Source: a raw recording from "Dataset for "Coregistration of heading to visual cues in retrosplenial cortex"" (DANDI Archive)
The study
Awake mice are head-fixed in a round, air-floated chamber with visual cues on its wall, while calcium activity is imaged through a cranial window in posterior dysgranular retrosplenial cortex. The collection, covering local excitatory neurons or incoming axons under several kinds of rotation, was made to ask how this cortex relates heading to visual landmarks.

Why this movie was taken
It is one recording of many, not chosen for its content, and may be uneventful. Female mouse SKKS091 (TITL-GCaMP6s, Slc17a7-Cre) expresses GCaMP6s in excitatory neurons; brightening reports calcium rises from firing. A motor turns wall and floor around the mouse; the star-and-bar pattern repeats every 180 degrees. This is the first rotation block, lit according to the protocol. Heading starts at 285 degrees and advances about 20 degrees/s; full turns end at 18.0, 35.8 and 53.5 s. Cue positions were not recorded. Single grey fluorescence panel, 1.36 µm pixels, 150 frames 0.4 s apart, 0 to 59.6 s (timed at 10 raw frames/s as in the paper; the file states about 20). Four raw frames averaged per frame, central crop, sideways motion corrected, light smoothing, fixed contrast; focus shifts and bleaching uncorrected.

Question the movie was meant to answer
Does the activity of individual neurons vary with heading as the chamber turns, and if so, how does it relate to the repeated wall pattern and to successive turns?

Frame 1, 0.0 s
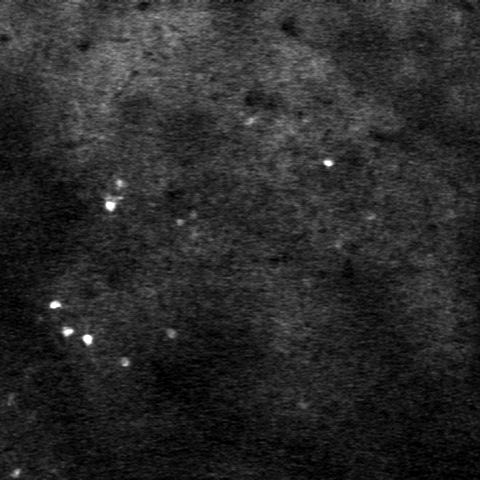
Excitatory neurons of posterior dysgranular retrosplenial cortex are being watched through their own calcium. Spikes open voltage-gated calcium channels, and GCaMP6s brightens as it binds the calcium that enters. It decays over a second or more, so any heading response will lag and smear across tens of degrees at 20 degrees/s. From other work, this cortex combines visual landmark input with head-direction signals, partly from anterior thalamus, and some of its cells fire over a limited range of headings. Here the mouse is turned passively past a pattern that looks the same every 180 degrees. A cell driven by the view alone should respond twice per turn at opposite headings, whereas one tied to a single heading should respond once, and either should recur on later turns.

At the start, at 285 degrees, activity looks sparse. A handful of compact, soma-sized cells are very bright, including a loose group of three and one isolated cell, while a few neighbours are dim. The diffuse glow between them is probably neuropil, the mixed processes of many labelled neurons, and the small dark gaps are probably vessels. One frame cannot tell recent firing from steadily high indicator or resting calcium, so the bright cells are not yet evidence of tuning.

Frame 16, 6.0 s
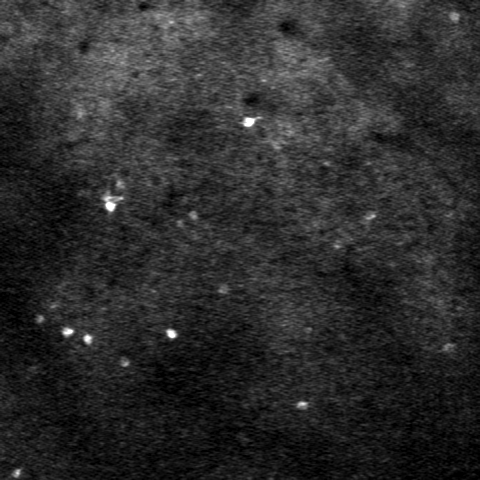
Different excitatory neurons have taken over the firing as heading advanced from 285 to about 45 degrees. The isolated bright cell faded between about 1 and 3 s, and one member of the group of three followed slightly later. Their starting brightness was therefore a transient, probably the GCaMP6s tail of spikes fired at or before the first frame. A process-bearing cell beyond the vessel flashed at 1.2 to 1.6 s, near 315 degrees, and then sank slowly. A dim cell below the vessel rose at 2 s, sank by 4.8 s and then flared at 6 s, lighting a short attached process. Another dim cell, near the group of three, also flared by 6 s.

Because cells moved in opposite directions while several neighbours stayed bright, focus drift alone is an unlikely cause; separate bursts of firing fit better. The steadily bright cells may be firing persistently or simply hold high indicator or calcium. This succession is what heading-selective firing would produce, but spontaneous activity or arousal would look similar. Half a turn and a full turn after each flare will be the first tests: near 10 and 19 s for the process-bearing cell, near 15 and 24 s for the two that flared at 6 s.

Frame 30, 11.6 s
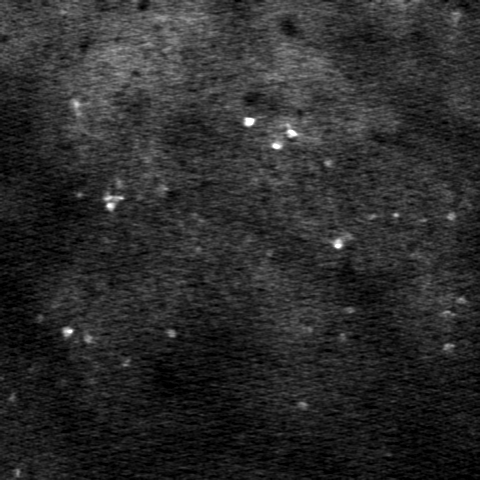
Activity passes to a new set of excitatory neurons as heading advances from about 45 to 157 degrees, and these cells switch on in sequence. The isolated cell that was bright at the start fires again at 8 s, near 90 degrees, and soon weakens, so its activity is not confined to its starting heading. A second isolated cell, farther from the vessel, builds from 8 s and stays bright after 9.6 s. Two neighbours of the cell below the vessel follow: the lower rises from 8.8 to 9.6 s, and the process-bearing one that flashed at 1.6 s rises by 10.8 s, roughly half a turn after that flash. A very small spot, perhaps a dendrite or the edge of a soma, lights at 10 s near 128 degrees. Adjacent cells starting at different times suggests separate spike bursts, not one shared input.

The cell below the vessel stays bright for the whole interval, across more than 110 degrees. That outlasts a typical GCaMP6s tail, so it probably kept firing and is either broadly tuned or not tuned to heading. In the row of three bright cells, the middle one and one end cell dim while the other end cell persists. Slow focus drift may add to such losses, but hardly explains the staggered onsets.

If the pattern drives the late risers, they should flare again around 17 to 20 s; single-heading cells should wait until about 26 to 29 s.

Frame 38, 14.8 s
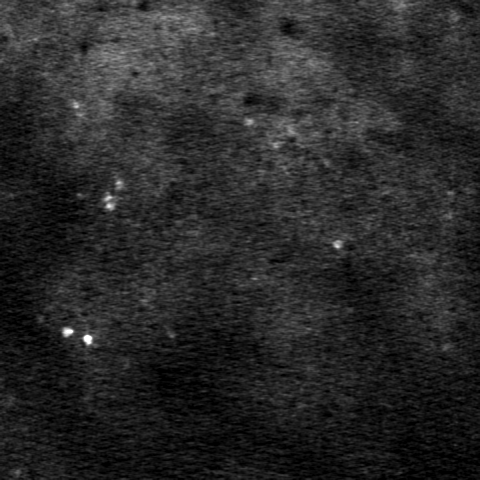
The active set of excitatory neurons shrinks as heading advances from about 157 to 221 degrees. The cell below the vessel and its two neighbours, which switched on at different times, fade together, most clearly between 12 and 14.4 s. That pace fits GCaMP6s unbinding calcium after firing stops. Many dim cells and processes are lost over the same seconds, so a reduced shared drive or a focus shift probably contributes.

Against this decline, the middle cell of the row of three fires again: it flares sharply between 13.6 and 14.4 s, near 200 to 213 degrees, while its neighbour stays steadily bright. A change in one cell alone points to a real burst, and its return within the first turn could reflect the repeated pattern or spontaneous firing.

The cell below the vessel was bright for about 7 s and is fading as its half-turn test arrives. This favours broad single-heading or untuned activity over strict pattern repetition, though a response in the next second or two could still change that.

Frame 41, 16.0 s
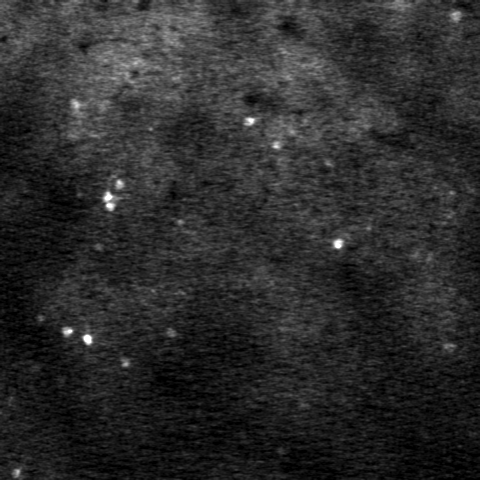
Scattered excitatory neurons brighten almost together as heading moves from about 221 to 245 degrees, reversing the earlier decline. A neighbour of the cell below the vessel leads by 15.2 s. An isolated cell and one cell of the tight cluster strengthen by 15.6 s, when a faint cell beyond the bright pair also appears. The cell below the vessel rises from 15.6 to 16.0 s. Near-synchrony across the field suggests a shared input, perhaps the view or arousal. A return to focus could contribute, though the bright pair barely changes and the neuropil hardly brightens.

My lean against pattern repetition for the cell below the vessel was premature: it is brightening again close to half a turn after its 6 s flare, as a response to the repeated view would. Because so many cells recover with it, including ones first active at other headings, this is weak evidence. Recurrence near 24 to 25 s, without a field-wide rise, would be stronger.

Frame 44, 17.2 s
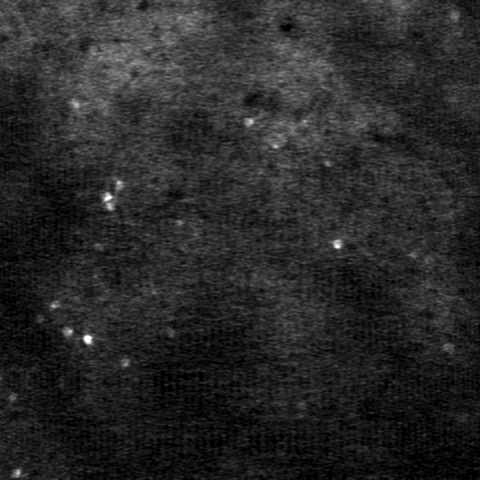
The shared rise now reverses as heading moves from about 245 to 269 degrees. The cell below the vessel dims between 16.0 and 16.8 s. Its lower neighbour and the isolated cell also weaken, and one member of the tight cluster fades by 17.2 s. This fall, within about a second, is quick for GCaMP6s after strong firing, and the cluster cells change outline as they dim, so a small depth shift of the brain probably contributes to the fall and perhaps to the earlier rise. The bright pair's steadiest member is a poor control, because it may be saturated at this contrast.

Two other cells go the opposite way. One near the bright pair returns at 16.8 s and persists: it is the third member of the opening group, which faded in the first seconds, and it comes back more weakly as the first heading nears, a hint of single-heading recurrence. Another toward the field's edge strengthens from 16.4 s. They may be starting to fire or coming into focus. The cell below the vessel brightened only briefly, unlike its first 7 s episode, which further weakens the case for a pattern-repeated response.

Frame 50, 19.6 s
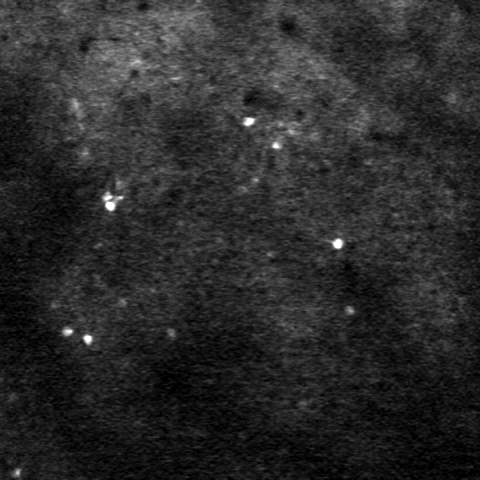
A new group of excitatory neurons fires as the first turn ends and heading passes from 269 through 285 to about 317 degrees. The isolated cell that first built from 8 s brightens from 17.6 to 18.0 s and stays bright, showing a short process, while the lower cell of the tight cluster climbs steeply until 18.4 s and also persists. A different isolated cell was bright at the start, and it stays dim as its starting heading returns, so it shows no recurrence here. The third member of the opening group does remain weakly lit through 285 degrees before fading by 19.6 s.

A neuron beyond the isolated cell appears at 18.0 s. The cell below the vessel and its lower neighbour strengthen by 19.2 to 19.6 s; that neighbour falls within the window predicted for pattern repetition, though one return could be chance.

Several dim cells fade while small dark gaps sharpen. A depth shift therefore probably contributes, but the staggered, sustained rises still suggest firing.

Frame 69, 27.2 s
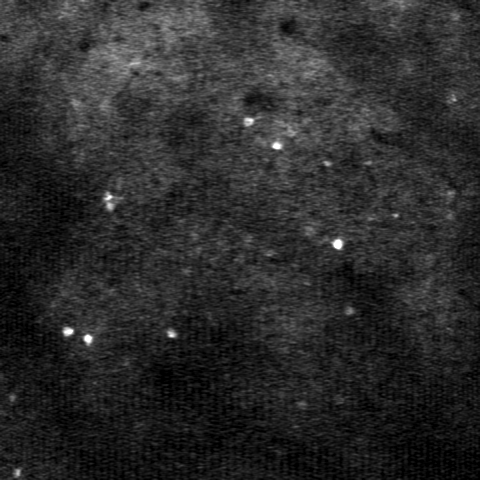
Excitatory neurons now meet their first full-turn test, as heading passes from about 317 to 111 degrees, and the order of the first turn is only partly repeated. The cell below the vessel peaks near 20.4 to 20.8 s, well before its old onset heading. It recovers by 24.8 s but has weakened by 26 s, unlike its sustained first-turn episode, so tight heading locking looks unlikely. Its lower neighbour strengthens from 24.8 to 27.2 s, close to its first-turn heading; its weaker 19.6 s rise leaves pattern repetition open. The process-bearing neighbour fires from about 20.4 to 24 s and then fades, roughly half a turn after its second episode and, allowing for loose timing, a full turn after its first.

The isolated cell that was bright at the start flares at 25.2 to 25.6 s, near 80 degrees, a full turn after its 8 s burst. That is a fair match for heading-related firing. The other isolated cell, farther from the vessel, stays active across headings where it had been dim, so it looks untuned. It dips at 23.2 s along with the lower neighbour and bright pair, probably through a depth shift, although the cluster and process-bearing neighbour stay bright. The cluster's lower cell fades later, by 27.2 s, fitting the end of a long burst.

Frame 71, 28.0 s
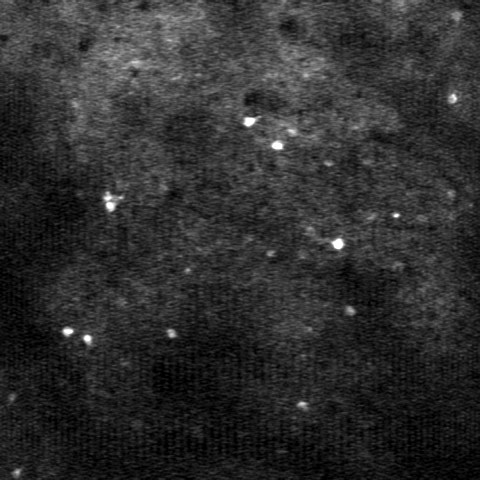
Several scattered excitatory neurons brighten within 0.8 s as heading moves from about 111 to 127 degrees. The cell below the vessel climbs steadily at 27.6 and 28.0 s and again lights its short process, while its lower neighbour stays bright. Both were also bright at these headings on the first turn, so broad heading-related activity in this pair gains some support, although the first cell's extra episodes at other headings still argue against clean tuning.

The sharpest return is in the very small spot that lit at 10 s: it climbs from 27.2 s to a peak at 28.0 s, almost exactly one turn later and near 130 degrees again, with nothing comparable in between. That is what single-heading firing would give. The cluster's lower cell is still dim at 27.6 s and flares by 28.0 s, so its fade by 27.2 s was a pause rather than the end of its activity. A cell near the field's edge rises over both steps, and another far from it jumps only at 28.0 s.

These staggered steps suggest separate bursts, perhaps helped by a common input. The row of three does not join in, and its end cell nearest the centre weakens slightly, so neither uniform arousal nor a simple focus gain explains everything, but tilt or depth shift could contribute.

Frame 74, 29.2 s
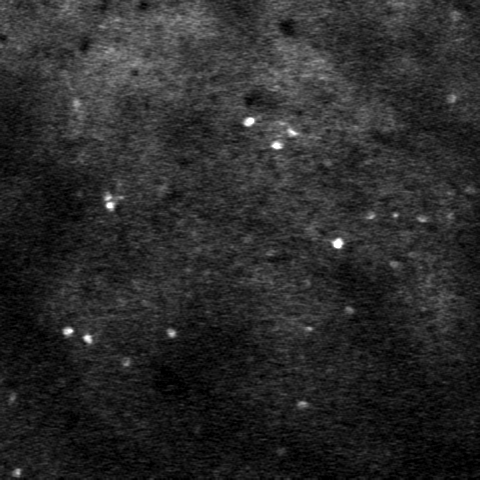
Some excitatory neurons are recruited while others fall back as heading moves from about 127 to 151 degrees. The process-bearing neighbour of the cell below the vessel, dim at 27.6 s, brightens by 28.4 s and stays bright to 29.2 s. This comes about a full turn after its episode near 11 s and, allowing for loose timing, half a turn after its last one. With its flash at 1.6 s that makes four episodes spaced by roughly half a turn, so it is now the best candidate here for a response to the repeated pattern, though the spacing is uneven and could still be chance.

The very small spot that peaked at 28.0 s is already losing calcium, as expected of a response confined to a narrow range of headings. A dim cell beside the row of three appears at 28.4 s and persists, and two cells beyond the isolated cell emerge one after the other. Meanwhile the cell near the field's edge and several dim cells weaken, and the cell below the vessel keeps a bright soma but loses sight of its process. Some small dark gaps sharpen as well, so a slight depth shift probably mixes with real firing. The isolated cell and lower neighbour remain bright.

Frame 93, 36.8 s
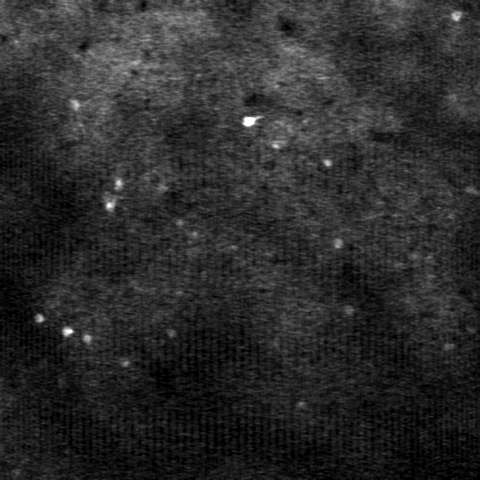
Excitatory neurons turn over again as the second turn ends and heading passes from about 151 through 285 to 305 degrees. The cell below the vessel and its process-bearing neighbour dim by 32.8 s, close to the heading of their first-turn fade. For the neighbour, both onset and offset now roughly recur after a full turn.

The cell below the vessel then strengthens from a low level at 35.6 s and flares by 36.8 s, lighting its process. Its last three peaks (about 20.4, 28 to 30 s, now) are roughly half a turn apart, so I was too quick to discount pattern repetition, although its first-turn episodes fit less well.

The isolated cell that was bright at the very start flares from 34.8 to 35.6 s, close to its starting heading of 285 degrees but two turns later. With its bursts at 8 and 25.6 s near 80 to 90 degrees, it has been active at two nearly opposite headings, as a repeated view could produce, although it was silent when 285 degrees came round at 18 s. The other isolated cell fades from 34.4 to 36.8 s, near the heading where it brightened a turn earlier, which argues against simple heading tuning. A cell beyond the row of three returns by 32.8 s. The cluster's lower cell weakens as its upper one brightens, so depth shift may contribute.

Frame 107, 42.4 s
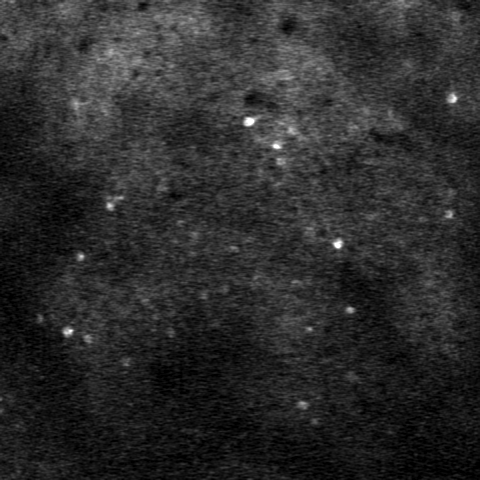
Excitatory neurons near the vessel partly repeat an earlier order of firing as heading moves from about 305 to 58 degrees. The cell below the vessel fades to a low level by 40.4 to 41.6 s, then flares at 42.4 s. It also dipped near 20 to 30 degrees and recovered near 45 to 60 on both earlier turns, so my view that it lacked heading locking was too strong. Its earlier peak still wanders.

Its process-bearing neighbour fires from 38.8 to about 40.8 s, one turn after its 20.4 to 24 s episode and two turns after its 1.6 s flash, which came some 30 degrees earlier. With its two longer bursts near 140 degrees, this strengthens the case for pattern repetition, loosely timed.

The lower neighbour jumps at 42.0 to 42.4 s. Just beyond it a cell that had been silent through two turns begins to glow from 41.2 s, so a new neuron is joining this group. Farther away, one cell builds from 39.6 s and another near the field's edge from 38.8 s, while the cluster's upper cell and an end cell of the row of three fade. The cluster's changing outline suggests depth shift contributes, but opposite, staggered changes favour firing.

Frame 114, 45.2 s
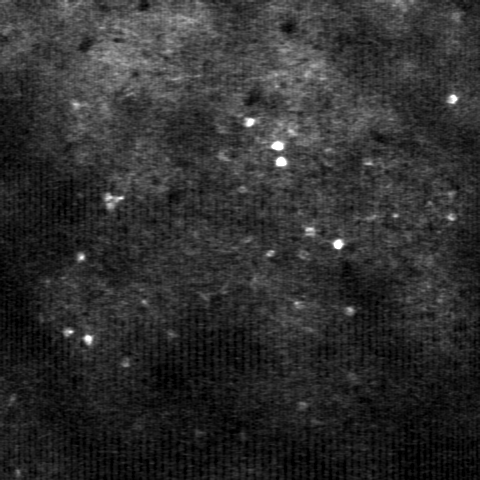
A newly recruited excitatory neuron takes its place beside the group below the vessel as heading moves from about 58 to 115 degrees. The cell nearest the vessel stays bright until about 44.4 s, then weakens. Its lower neighbour, which jumped at 42.4 s, builds by 43.2 s and holds. The neuron just beyond that one, silent until 41 s, climbs from faint at 42.4 s to among the brightest in the field by 44 to 45.2 s. It had no counterpart at this heading on the first two turns, so its arrival is not a repeated heading response; a change in its drive or a slow depth change could have brought it in. The process-bearing neighbour, by contrast, is only starting a weak rise at 45.2 s.

The very small spot that lit near 130 degrees on both earlier turns starts up again at 45.2 s, on schedule for a third single-heading response. Several faint ring-shaped cells appear with it as other dim cells vanish, so a depth shift that recurs with rotation could contribute, but it hardly explains the new neuron's steady climb.

In the row of three, one cell fades from 44.4 s while its neighbour nearer the centre brightens, which favours separate firing.

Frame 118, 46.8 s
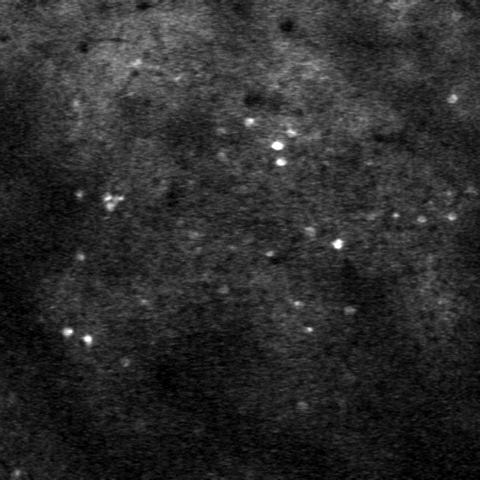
Firing shifts among only a few excitatory neurons as heading moves from about 115 to 148 degrees, with no new field-wide burst. The very small spot that lit near 130 degrees on both earlier turns is bright from 45.6 to 46.4 s, again near 130 degrees, and is fading by 46.8 s. It has now lit once per turn at the same heading three times running, the clearest sign so far of single-heading activity. A faint cell nearer the centre peaks with it, as it did more weakly on both earlier turns, so a depth movement that recurs with rotation remains an alternative.

In the compact trio nearest the large dark vessel, the lowest cell shrinks and dims by 46.8 s and the one nearest the vessel weakens more gradually, while the middle cell stays bright. The process-bearing neighbour beside them sharpens from 45.6 s and persists, weakly, near the heading of its bursts on the first two turns and somewhat under half a turn after its last one. That again fits pattern repetition loosely.

Elsewhere, a bright cell far from its neighbours holds until about 45.6 s, then falls by 46.8 s. In the bright pair, one member brightens by 46.4 s while its partner barely changes, which favours a local spike burst over a shared input. Several dim cells fade and fine dark gaps sharpen by 46.8 s, so a depth shift probably contributes to the late losses.

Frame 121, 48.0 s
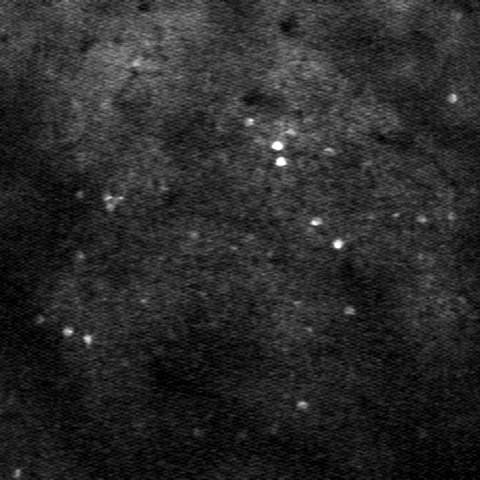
Several scattered excitatory neurons brighten abruptly at the end of this step, as heading moves from about 148 to 173 degrees, while others continue to fade. The lowest cell of the trio near the vessel weakens further until 47.6 s and is bright again at 48.0 s, so its earlier dimming did not end its activity. A compact cell appears beside the fading dim neighbour of the isolated bright cell, and another appears beyond the trio. A faint cell far below them begins to stand out at 47.6 s and is clearly brighter by 48.0 s.

GCaMP6s can rise within 0.4 s after a spike burst, so firing could explain these gains. However, the trio's lowest cell and a cell near the field's edge dip and recover together, while the tight cluster and many dim cells fade. A brief depth shift therefore probably contributes. If the repeated pattern drives the new arrivals, they should return near 57 s.

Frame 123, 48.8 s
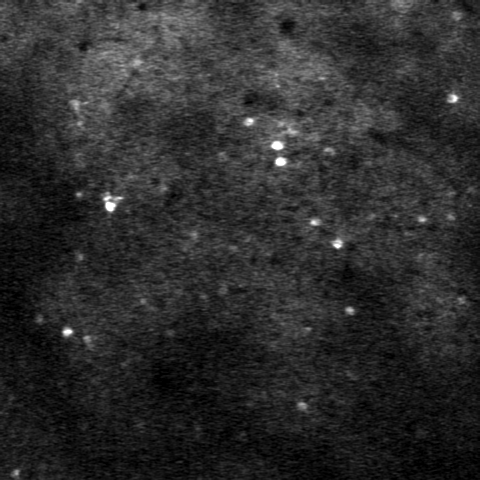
The lower cell of the tight cluster fires a strong burst as heading moves from about 173 to 189 degrees. It is still dim at 48.4 s and very bright by 48.8 s, while the cells touching it gain only modestly. GCaMP6s can climb this fast after a volley of spikes, and so large a gain in one cell is hard to explain by focus alone. Its earlier flares began near 285 and 127 degrees, so these onsets share neither one heading nor opposite headings. Spontaneous firing or arousal now seems more likely for this cell than heading or pattern tuning.

Elsewhere, the cell near the field's edge brightens steadily over both steps, and the trio cell nearest the vessel recovers by 48.8 s. In a separate pair, one cell strengthens while its neighbour fades, favouring independent firing. However, faint cells and processes emerge together by 48.8 s as other dim cells vanish, so a small depth shift probably contributes to those.

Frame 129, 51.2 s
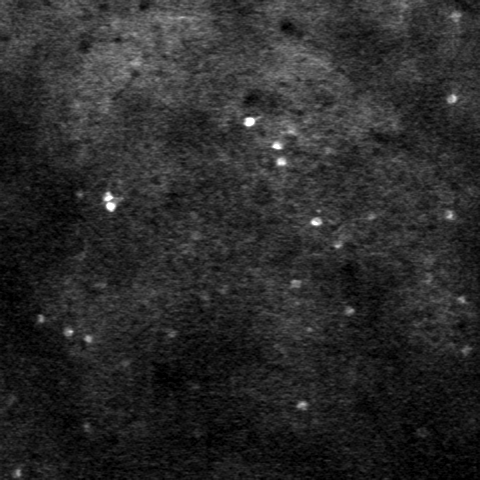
The cell below the vessel fires again as heading moves from about 189 to 238 degrees, while the two bright cells beneath it quieten. It changes little until 49.6 s, then brightens sharply by 50.4 s with its process lit, and holds. The middle and lowest cells of the trio both weaken by 50.8 to 51.2 s, so neither a shared input nor a focus gain easily explains the rise. The process-bearing neighbour stays dim.

This onset falls a little under half a turn after its 42.4 s flare and near the heading of its brief 16 s rise. With its 6 s flare and 24.8 s recovery, that supports some influence of the repeated pattern. However, it was dim near this heading on the second turn and has fired at other headings, so any such tuning is unreliable.

The tight cluster's upper cell joins the still-bright lower cell from 50.4 s, suggesting a separate burst. In the separate pair, one cell peaks near 50.0 s as its partner fades. Faint cells changing together by 51.2 s suggest some depth shift.

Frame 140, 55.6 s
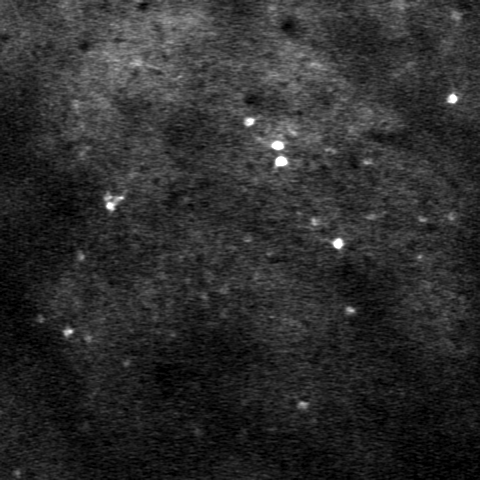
The two cells beneath the one below the vessel recover as it quietens, while heading passes from about 238 through 285 to 327 degrees. The top cell dims gradually until 53.6 s, at a pace fitting GCaMP6s decay after a burst. The middle and lowest cells of the trio brighten by 52.0 s, strengthen to 53.6 s and stay bright to 55.6 s, so their quietening at 51.2 s was brief.

This comes about half a turn after a similar exchange at 42.4 to 45.2 s, but it is weak evidence for pattern repetition. The two lower cells have been bright almost continuously since about 44 s, interrupted only by short dips, and the lowest was silent for the first two turns. Its sustained activity across more than half a turn argues against heading or pattern tuning in that cell.

In the separate pair, the partner that faded earlier flares from 52.4 to 53.6 s, showing a short process, while its neighbour declines. The tight cluster's upper cell also fades. Such opposite changes in adjacent cells favour firing over focus drift, though shifting faint cells suggest some depth movement.

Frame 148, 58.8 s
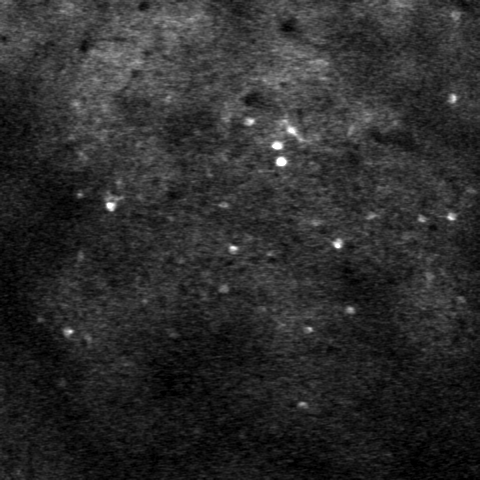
The process-bearing neighbour of the cell below the vessel fires again, as heading passes from about 327 through zero to 32 degrees. It is only faint until 57.6 s, strengthens by 58.4 s and is bright by 58.8 s, with thin processes visible on both sides. Other trio cells dim over the same step, so a real spike burst filling soma and processes with calcium is likely. It is the same cell that fired at about 20 to 24 s and 39 to 41 s; this onset is close to one turn after the end of the last episode and later in heading than its earlier starts. Its episodes therefore keep a loose half-turn spacing, although the slot near 50 s was weak or missed.

Below the trio, a cell faint at 57.2 s brightens by 58.4 s and holds. Two others appear then and weaken by 58.8 s.

The isolated bright cell, the cell near the field's edge, the cluster's upper parts and two trio cells weaken together, so a depth shift probably contributes. Of the 48 s arrivals, the one beyond the trio brightened again at 56.0 s, about 150 degrees after its first appearance and close to the half-turn test. The one beside the isolated cell kept fading and the faint one far below hardly changed, so support for pattern repetition is mixed.

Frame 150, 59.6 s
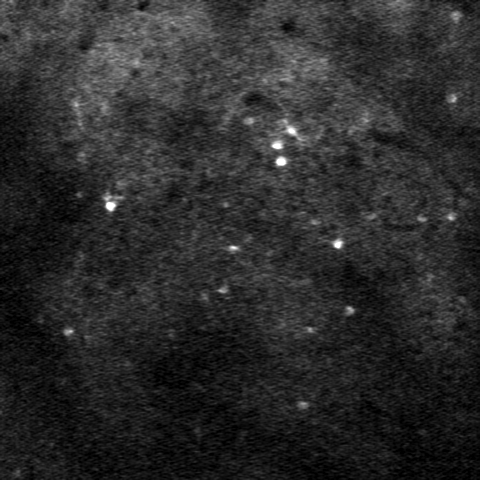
The process-bearing neighbour beside the vessel keeps its calcium high as heading moves from about 32 to 48 degrees, with soma and flanking processes still bright at 59.6 s. The episode therefore outlasts its onset and overlaps the later part of its 20 to 24 s one a turn-multiple earlier.

The cell closest to the vessel fades over both steps, although it had recovered near this heading on each earlier turn; the movie ends before the rest of that range is tested. The lower cell of the tight cluster and one cell in the middle of the field strengthen by 59.6 s. Several outlying cells dim, and a thin beaded process appears as other faint cells disappear, so a small depth shift probably contributes.

Across just over three turns, activity is sparse and changeable, and most bright cells follow neither heading nor pattern. A few do better: one very small spot lit near 130 degrees on all three full turns and at no other heading comparably, while the process-bearing neighbour and the isolated cell of the opening frame returned loosely at opposite headings. Three turns are too few to exclude chance or depth movement tied to rotation, so longer recordings with a focus reference would be needed.

